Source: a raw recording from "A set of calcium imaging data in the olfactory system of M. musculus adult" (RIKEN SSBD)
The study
In vivo two-photon GCaMP imaging of the adult mouse olfactory system (sensory neurons, their axon terminals in the olfactory bulb, and mitral/tufted cells), comparing activity during nasal airflow and during odors at several dilutions.

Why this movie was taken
It is one of a series of repeated trials at different airflow rates in the same field (posterior3); this is trial 3 at rate 300 (probably mL/min). It shows olfactory sensory neuron axon terminals in glomeruli of the olfactory bulb, labelled with GCaMP (variant not recorded; brighter when calcium rises). Both panels show the same 509 x 509 µm field, 1.99 µm per pixel. Left: fluorescence in gray, fixed contrast, lightly smoothed. Right: dF/F against the mean of 0-9 s: black no change, red +12%, yellow +32%, white +60% or more, blue -10%, cyan -20%. There are 104 frames, 0.429 s apart (3-frame running mean), from 0.0 to 44.2 s. Stimulus times are not recorded; airflow onset at about 13 s is only inferred from other sampled trials, and its end is unknown. Motion and bleaching are not corrected. Single sniffs cannot be resolved; fast flicker or banding may be aliasing.

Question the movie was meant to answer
Does nasal airflow at this rate change calcium in the axon terminals, and if so in which glomeruli, when and in which direction?

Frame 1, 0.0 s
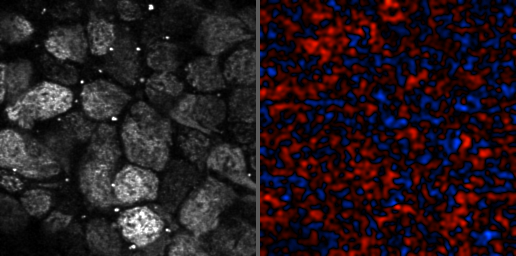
Each rounded territory here is a glomerulus, where olfactory sensory neurons expressing the same odorant receptor converge their axons onto mitral, tufted and periglomerular cells. Only the sensory axons carry GCaMP, so the textured neuropil, mostly 50-120 µm across, is packed presynaptic terminals. One elongated territory is about 180 µm long and could be two glomeruli pressed together. The dark seams between glomeruli probably hold unlabelled juxtaglomerular cells, glia and vessels, and the tapering strands beside a few glomeruli are probably axon bundles entering them.

When spikes reach these terminals, voltage-gated calcium channels open; the calcium drives glutamate release and brightens GCaMP. GABA and dopamine from local interneurons can restrain that entry. Other work shows that many sensory neurons also respond to air pressure, apparently through the same cAMP cascade that odorants use, so airflow alone could excite some glomeruli. A fall could mean less spontaneous or breathing-driven input, or presynaptic inhibition.

The terminals now appear to be at rest. Small rises and falls intermingle, mostly without following glomerular outlines, as expected from noise within the baseline window. Rises slightly outnumber falls and reach only about 5% in the top-edge and upper-left glomeruli, too little to read as receptor-specific input. Glomeruli differ strongly in resting brightness, but that could reflect GCaMP level, axon density, focal depth or resting calcium, so it does not rank their activity.

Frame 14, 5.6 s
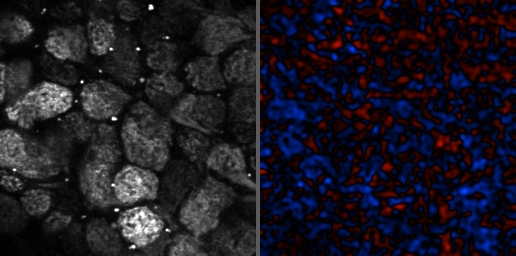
The sensory terminals stay at rest through these 5.6 s. No glomerulus brightens or dims as a unit and holds the change, and the weak rises and falls are redistributed from one moment to the next. The faint dimming now scattered over several glomeruli, including some toward the lower right, runs across glomerular borders and was not there a second earlier. A true change in receptor-specific input should instead follow one glomerulus's outline, because all its axons share a receptor.

Rest does not mean silence. Olfactory sensory neurons fire spontaneously, and breathing can drive some of them, so low, balanced calcium entry and extrusion probably continues below what this recording resolves. The brief broad bands, spanning glomeruli and the seams between them, could be aliased breathing-linked movement or scan noise rather than shared presynaptic activity. The interval therefore serves as a steady reference for any later airflow response.

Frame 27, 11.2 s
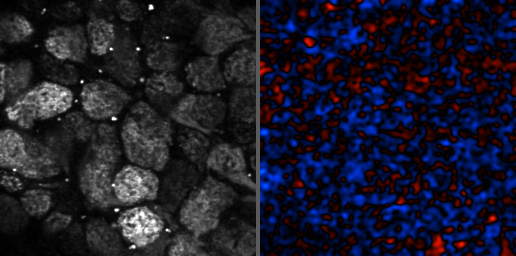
The sensory terminals remain near rest through 11.2 s, with no sustained receptor-specific calcium response before the inferred airflow onset. The closest candidate is the small, dim glomerulus right of centre. Its terminals were patchily brighter around 5.6-6.4 s, dimmed by roughly 10% around 9.4-10.3 s, then returned close to baseline. That could reflect a brief change in spontaneous or breathing-driven spiking in its axons, but in such dim neuropil it could equally be noise or slight focal movement, and the running mean makes flicker seem more persistent.

The two brightest glomeruli also waver in both directions without holding a change, so these swings set the level a real response must exceed.

Weak dimming is now slightly more common and spans glomeruli and the seams between them. Since the baseline window has ended, uncorrected bleaching or drift explains this better than presynaptic inhibition or lost sensory input.

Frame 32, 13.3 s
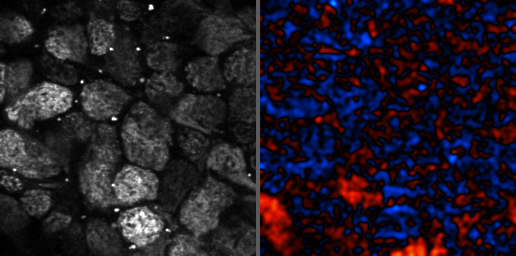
Sensory axons of a few receptor types have begun to load their terminals with calcium, the first coordinated change that follows glomerular territory. Between 12.9 and 13.3 s the dim glomerulus in the lower-left corner rises as a unit by roughly 10-20%, together with dim neuropil adjoining it along the bottom edge, while the lower part of the elongated glomerulus beside the bright round one rises less. A third rise, of about 15%, appears in dim neuropil at the lower edge beneath the lowest bright glomerulus. Its terminals were flat until 12.9 s; the spot beside it that had already been raised since about 10 s lies in a different territory and hardly changes now.

The timing fits the inferred airflow onset: pressure, or faster delivery of ambient odorants, probably depolarises these neurons in the nose, and their spikes open presynaptic calcium channels. The running mean blurs the onset by about a frame and softens its steepness.

Most glomeruli show no comparable change, arguing against a field-wide focal shift and for receptor-selective input. Weak dimming on the two bright lower glomeruli remains within their earlier wavering, so suppression is not established.

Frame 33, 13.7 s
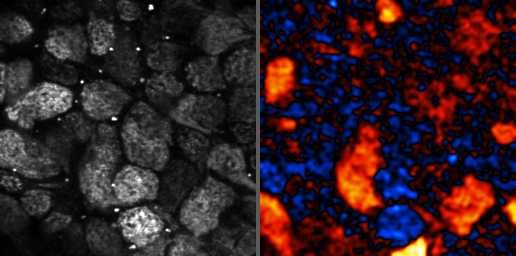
Airflow-linked excitation now reaches the terminals of many receptor types within one frame. The elongated glomerulus fills along its whole length and the large lower-right one joins it, each by about 15-20%. Discrete rises of a similar size also appear in the left-edge, small top-edge and two right-edge glomeruli, with weaker ones centre-right and upper right. The lower-edge neuropil is strongest, near 50%, confirming the onset seen there at 13.3 s.

Near-synchronous recruitment suggests one stimulus in the nose, probably pressure or swept-in ambient odorant, depolarising separate receptor populations. The apparent lead of lower glomeruli at 13.3 s may simply mean a top-to-bottom scan reached them later, after onset.

The lowest bright glomerulus now dims as a unit by roughly 5-8%, strengthening the case for suppression; its bright upper neighbour dims more patchily. Reduced tonic spiking or GABA-mediated presynaptic inhibition could cause this, but small focal movement remains possible until it persists.

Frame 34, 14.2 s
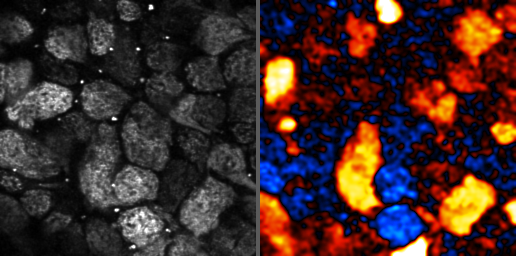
Airflow-linked input is still rising: in most responding glomeruli, spikes load the terminals faster than calcium is cleared. The top-edge and lower-edge glomeruli reach about 60% or more, the left-edge one about 50%, and the elongated and lower-right ones about 30-35%. The lower-left glomerulus, an early riser, has gained little. Such differences probably reflect receptor-specific drive, though low resting fluorescence inflates dF/F.

Weaker receptor populations are now resolved. Upper-left-of-centre and upper-right glomeruli fill in, and centre-right the bright tapering neuropil rises more than the glomerulus above it, while the dim glomerulus beside it stays near rest.

The dimming strengthens too: both bright lower glomeruli now fall as units by roughly 8-10%, sharply bordering the rising elongated one. Whole-territory decreases favour real suppression over sideways movement, although overlapping averages limit the evidence for persistence. Their sensory neurons may be firing less. Interneurons driven by active neighbours are a weaker candidate, because GABA-B inhibition of these terminals is known to act largely within a glomerulus (PMC7335155).

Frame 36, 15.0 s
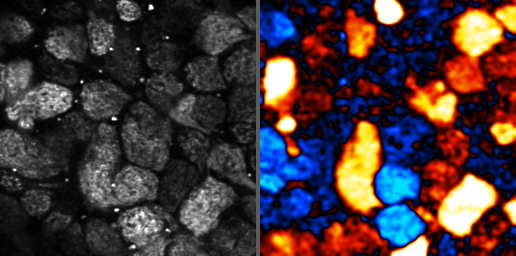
Airflow now drives the receptor channels apart: some terminals keep gaining calcium, more lose it, and one population has already let go. The lower-right glomerulus climbs to about 55-60% and the upper-right one to nearly 50%, so spikes still outpace clearance there, while the elongated glomerulus levels off near 40-45%, as if entry and extrusion are approaching balance.

The lower-left corner glomerulus, an early riser, falls to just below baseline by 15.0 s while others climb; the bottom-edge neuropil that rose beside it stays up. Its axons probably received only a brief burst, through receptor adaptation or presynaptic inhibition; GCaMP decay alone would not set it apart.

Suppression deepens to roughly 15-20% in the two bright lower glomeruli and outlines others: the large left-edge glomerulus, the small one below it and one at upper left. It has now outlasted the averaging window since 13.7 s, making noise unlikely. Excited terminals are so widespread that most suppressed glomeruli lie within about 30 µm of some, so position alone cannot test whether neighbours cause it. GABA-B inhibition of these terminals acts largely within a glomerulus in other work (PMC7335155), and these glomeruli show no excitation of their own first, which favours lost tonic or breathing-driven firing.

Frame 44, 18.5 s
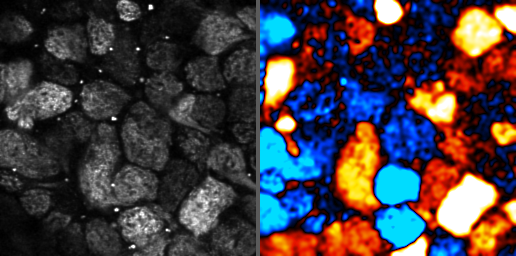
Airflow-linked input has passed from recruitment into a sustained phase, with receptor channels adapting differently while suppression spreads. The lower-right, top-edge and left-edge terminals all sit at the 60% display limit, but they are not alike beneath it: raw fluorescence in the lower-right glomerulus climbs to a plateau by about 16 s, so its neurons are probably driven steadily, while the left-edge one already eases. The elongated glomerulus declines from about 40-45% to 30%, and the small upper-left-of-centre one weakens mainly by 16.3 s. Calcium feedback on transduction in the sensory cilia, or presynaptic inhibition, could cause this decline. A lower-right corner population instead rises late, to about 25%.

Suppression builds over seconds: both bright lower glomeruli reach the -20% display limit by 16.3 s, the left-edge and upper-left ones by 17.6 s, and raw fluorescence keeps falling past it. Falls this large imply appreciable resting calcium, probably from tonic or breathing-driven firing. The early riser in the lower-left corner drops across its whole territory to the same limit, a reversal within one receptor population. The bright left-of-centre glomerulus turns from faint excitation to weak suppression. Bleaching cannot explain this selective pattern, since a non-responding glomerulus at right stays near baseline.

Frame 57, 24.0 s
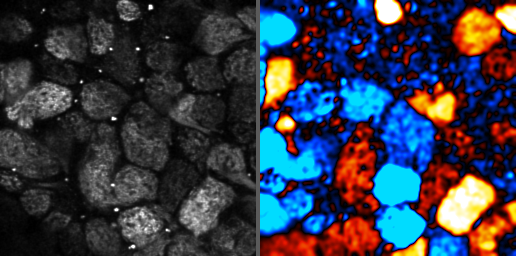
Airflow-linked excitation wanes slowly to 23.2 s, in some glomeruli only, and then falls abruptly, while suppression persists. The elongated glomerulus slips from about 30% to 20% and then to a patchy 10%. The upper-right one eases from about 50% to near 40% before dropping to about 25%, and the lower-edge neuropil loses about half its signal. The lower-right one hardly declines until the step, when it finally falls below the 60% display limit in places. The upper-left-of-centre glomerulus returns to baseline. The top-edge one still exceeds the display limit, but its fluorescence has begun to fall too. The slow phase fits continuing receptor adaptation.

The shared late step suggests a common cause, probably airflow ending and spikes dropping below calcium clearance. Suppression is not released with it: the bright lower pair, the large left-edge and the lower-left corner glomeruli hold their lowest levels. The glomerulus just above the elongated one, falling gradually since 18.5 s, reaches nearly -20%, and the large central one deepens slightly. One small suppressed glomerulus below the large left-edge one has instead been recovering throughout. Slow GABA-B inhibition or delayed recovery of tonic firing could outlast the stimulus. Because most suppressed terminals hold while excited ones fall, a breathing fluctuation or focal change is an unlikely main cause, though offset is still inferred.

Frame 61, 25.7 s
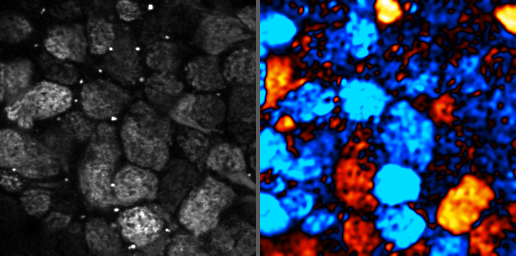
Airflow-driven input is now being withdrawn from most excited receptor channels, and clearance empties their terminals. The upper-right glomerulus falls smoothly from about 25% to baseline, the centre-right tapering neuropil from about 40% to 10%, the lower-right one from above 50% to just over 20%, and the left-edge one to about 20%. This shared decay over about 1-2 s fits spikes dropping sharply, followed by calcium extrusion and GCaMP unbinding, so airflow offset near 23-24 s looks likelier. The elongated glomerulus bottoms out near 5% around 24.5-24.9 s and is already rising again by 25.7 s, so its axons are probably regaining spikes while others fall silent.

Suppression begins to lift. The lowest bright and large left-edge glomeruli recover visibly; the bright round one stays pinned at the -20% display limit, but its fluorescence, some 40% down at worst, has also started to climb. The glomerulus above the elongated one instead deepens until about 25.3 s, and the lower-left corner barely moves. These opposite changes weaken the earlier focal-shift explanation. The once-excited upper-left-of-centre glomerulus undershoots to nearly -20%, probably because its neurons' tonic firing is depressed after activation, or because GABA-B inhibition of its terminals outlasts the drive.

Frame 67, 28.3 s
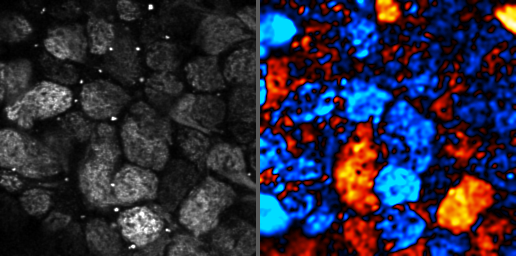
Suppression is now lifting gradually from many terminals, while one excited population regains calcium as others keep clearing it. The glomerulus above the elongated one recovers from about -20% to -14%. The upper-left-of-centre, large left-edge and lowest bright glomeruli also move toward baseline. The bright round one emerges from the display limit only by 28.3 s, but its fluorescence has been climbing steadily, from about 35% to 23% below rest. This recovery argues against bleaching as the main cause of their dimming, and fits returning tonic firing or waning presynaptic inhibition. The upper-left glomerulus recovers too, hidden below the limit, whereas the lower-left corner gains very little, so the pace is receptor-specific.

The elongated glomerulus climbs steadily from about 10% to 20%. Passive clearance cannot raise calcium, so its axons are probably firing more, or their calcium channels are being released from inhibition. Meanwhile the top-edge glomerulus falls to about 25% and the left-edge one to near 10%, while the lower-right one stays just over 20%. This rebound without general re-excitation fits a post-airflow phase, but offset remains inferred.

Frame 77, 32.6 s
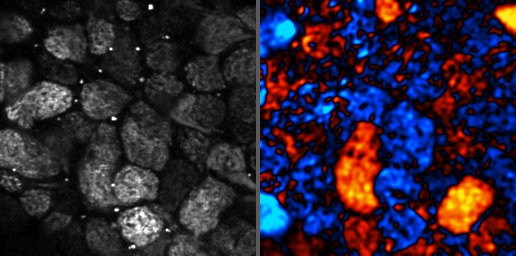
Suppression continues to lift, while some excited terminals hold a raised calcium level. The bright round glomerulus continues its recovery from just above -20% to roughly -8%, mostly by 30.5 s. The glomerulus above the elongated one also moves closer to baseline, and suppression in the upper-left one shrinks to a patch. The lower-left corner remains beyond the -20% display limit and regains only a little fluorescence, and the large central glomerulus barely changes, so recovery still differs between receptor types. Returning tonic firing or waning presynaptic inhibition would both fit.

The elongated glomerulus stops climbing and stays near 20%, and the lower-right one stays a little above that. Terminals emptied within a second or two after 24 s, so these plateaus probably need continued spiking, perhaps from lingering odorant or persistent transduction in the cilia. By contrast, the top-edge glomerulus falls to just under 20%, and the small centre-right patch brightens briefly around 30 s and then fades. The elongated glomerulus holds while its round neighbour recovers, which makes movement across their shared border an unlikely cause.

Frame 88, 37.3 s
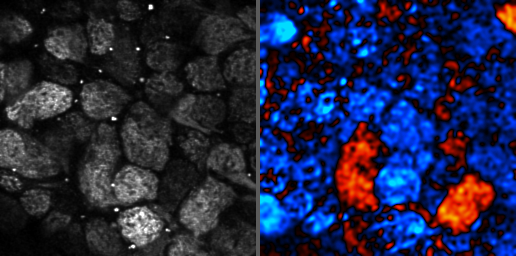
The excited terminals are slowly giving up their remaining calcium. The lower-right glomerulus eases from just over 20% to about 15%, the upper-right corner one from above 30% to about 20%, and the top-edge one nearly reaches baseline. This is far slower than the 1-2 s emptying after 24 s, so residual spiking is probably waning while clearance keeps pace. The elongated glomerulus holds near 20% until about 35 s, then drops to about 12%.

Suppression no longer lifts uniformly. The lower-left corner now emerges from the display limit, becoming patchier near -16%; its fluorescence had been creeping up before and gains most by 36.5 s, so its input is probably returning on its own slow course. The bright round glomerulus instead slips back from about -7% to -12%, mostly after 36.5 s.

That last dip spans both response classes and glomeruli that had not responded at all, each by a few percent. It is therefore better explained by a field-wide focal or breathing-related change than by renewed inhibition, and it probably accounts for part of the late drop in the elongated glomerulus. The field does not shift sideways during it.

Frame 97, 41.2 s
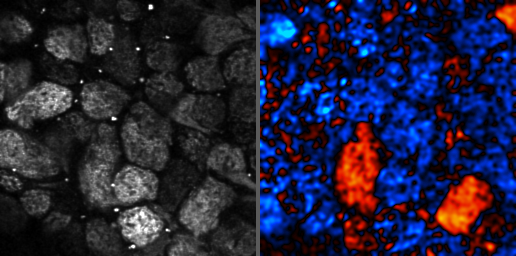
Suppression resumes lifting, while the last excited terminals hold the calcium they still have. The bright round glomerulus recovers from about -12% to -6%, mostly between 38.6 and 39.9 s. Its dip before 37.3 s was therefore brief, which favours a focal or breathing fluctuation over a new wave of inhibition. The lower-left corner, slowest to recover, rises from about -16% to -10%, and the lowest bright and large central glomeruli also approach baseline. Bleaching cannot produce these rises; returning tonic firing or fading presynaptic inhibition probably does. The upper-left glomerulus lags at about -15%, so recovery still depends on receptor type.

The elongated glomerulus holds near 13% and the lower-right one near 15%, and the upper-right corner stays near 20%. With clearance otherwise taking only a second or two, their axons probably still fire above their earlier rate. The centre-right patch, by contrast, breaks up toward baseline, leaving persistent excitation in only a few receptor populations.

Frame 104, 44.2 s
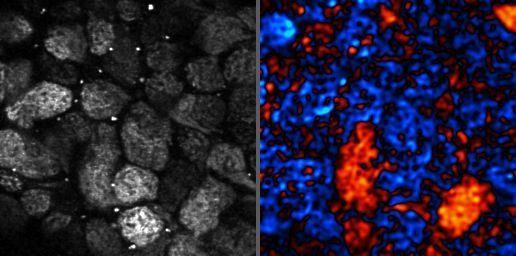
Most suppressed terminals are now close to their resting calcium, while a few excited receptor populations have still not let go. The bright round glomerulus, its lower neighbour and the lower-left corner fade into patchy near-baseline signal by 44.2 s, probably as tonic firing returns or presynaptic inhibition ends. The upper-left glomerulus now recovers as well, but only to about -10%, and the large central one stays slightly low, so recovery is incomplete.

The lower-right glomerulus edges up from about 15% to 20% by 42.9 s and keeps most of that, and the upper-right corner stays near 20%, which suggests continued spiking. The elongated glomerulus remains near 12%, a little patchier. Thin rises along the seams by its round neighbour suggest a slight focal change, so small differences there are uncertain.

Over this trial, probable airflow excited some receptor channels and suppressed others, mostly reversibly. Repeated trials and recorded stimulus times would be needed to establish the cause and whether the residual excitation is an after-effect.

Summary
Each glomerulus gathers the axon terminals of sensory neurons sharing one odorant receptor, so its calcium signal reports that receptor channel's spiking, subject to presynaptic inhibition. The terminals stayed near rest until about 12.9 s. Between 13.3 and 14.2 s, calcium rose in many separate glomeruli, while the two bright lower ones began to fall as units. By 18.5 s the channels had diverged: the lower-right, top-edge and left-edge terminals were at the +60% display limit, the elongated glomerulus had eased to about +30%, and several suppressed ones had passed the -20% limit. Some excitation waned slowly; most then collapsed over 1-2 s around 24-25.7 s, probably because sensory spiking dropped and terminals cleared their calcium. Most suppression held through this step, began to lift around 25 s, and faded over roughly 20 s at different rates in different glomeruli. The elongated glomerulus regained calcium from about 25 to 28.3 s; it, the lower-right one and the upper-right corner remained raised at 44.2 s, while the upper-left one was still low.

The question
Largely yes. Terminal calcium clearly changes in a glomerulus-specific way and in both directions. The 0.0 s frame shows rest; 13.7 s shows excitation of the elongated, lower-right, left-edge and top-edge glomeruli, beginning suppression of the bright lower pair, and a rise in the lower-left corner. At 18.5 s the upper-right and centre-right territories are also excited, while large left-edge, upper-left and lower-left-corner glomeruli are suppressed. The 32.6 and 44.2 s frames show incomplete recovery. Sharp, opposite changes in neighbours, beside a non-responding glomerulus that stays near baseline, argue against movement or bleaching as the main cause, though a few percent of dimming late on is field-wide. The other three trials at this rate repeat the onset near 13.3 s and the step near 24 s, so a stimulus of about 10 s is likely. Stimulus times are still missing, and pressure cannot be separated from carried odorants.

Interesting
1. Excitation reverses to suppression in some channels. The lower-left corner rises at 13.3-14.2 s, passes -20% by 18.5 s and recovers slowest; the upper-left-of-centre glomerulus undershoots near 25.7 s. Both recur in the other trials at this rate. In single trials at rates 50 and 100 the same corner is excited but does not fall below baseline, so the reversal may need strong flow. Tonic firing may be depressed after activation, or GABA-B inhibition, which acts largely within a glomerulus (PMC7335155), may outlast it. Pattern: fairly sure; mechanism and rate dependence: unsure. Test by blocking GABA-B receptors in the bulb while recording sensory-neuron spikes.

2. The elongated glomerulus rebounds from about 5% near 24.7 s to about 20% by 28.3 s while others empty. This could be off-excitation, trapped odorant or release from inhibition. Fairly sure of the rebound, which recurs in the other three trials at this rate. Test with logged airflow and respiration, and filtered air.

3. Suppression is deep in the bright lower pair and also in the dim lower-left corner, but weak in the equally conspicuous left-of-centre glomerulus. Resting brightness alone therefore probably does not predict suppression; tonic drive may differ. Unsure, because expression, depth and background are unknown. Test by naris closure, measuring each glomerulus's fall in calcium with a ratiometric sensor.

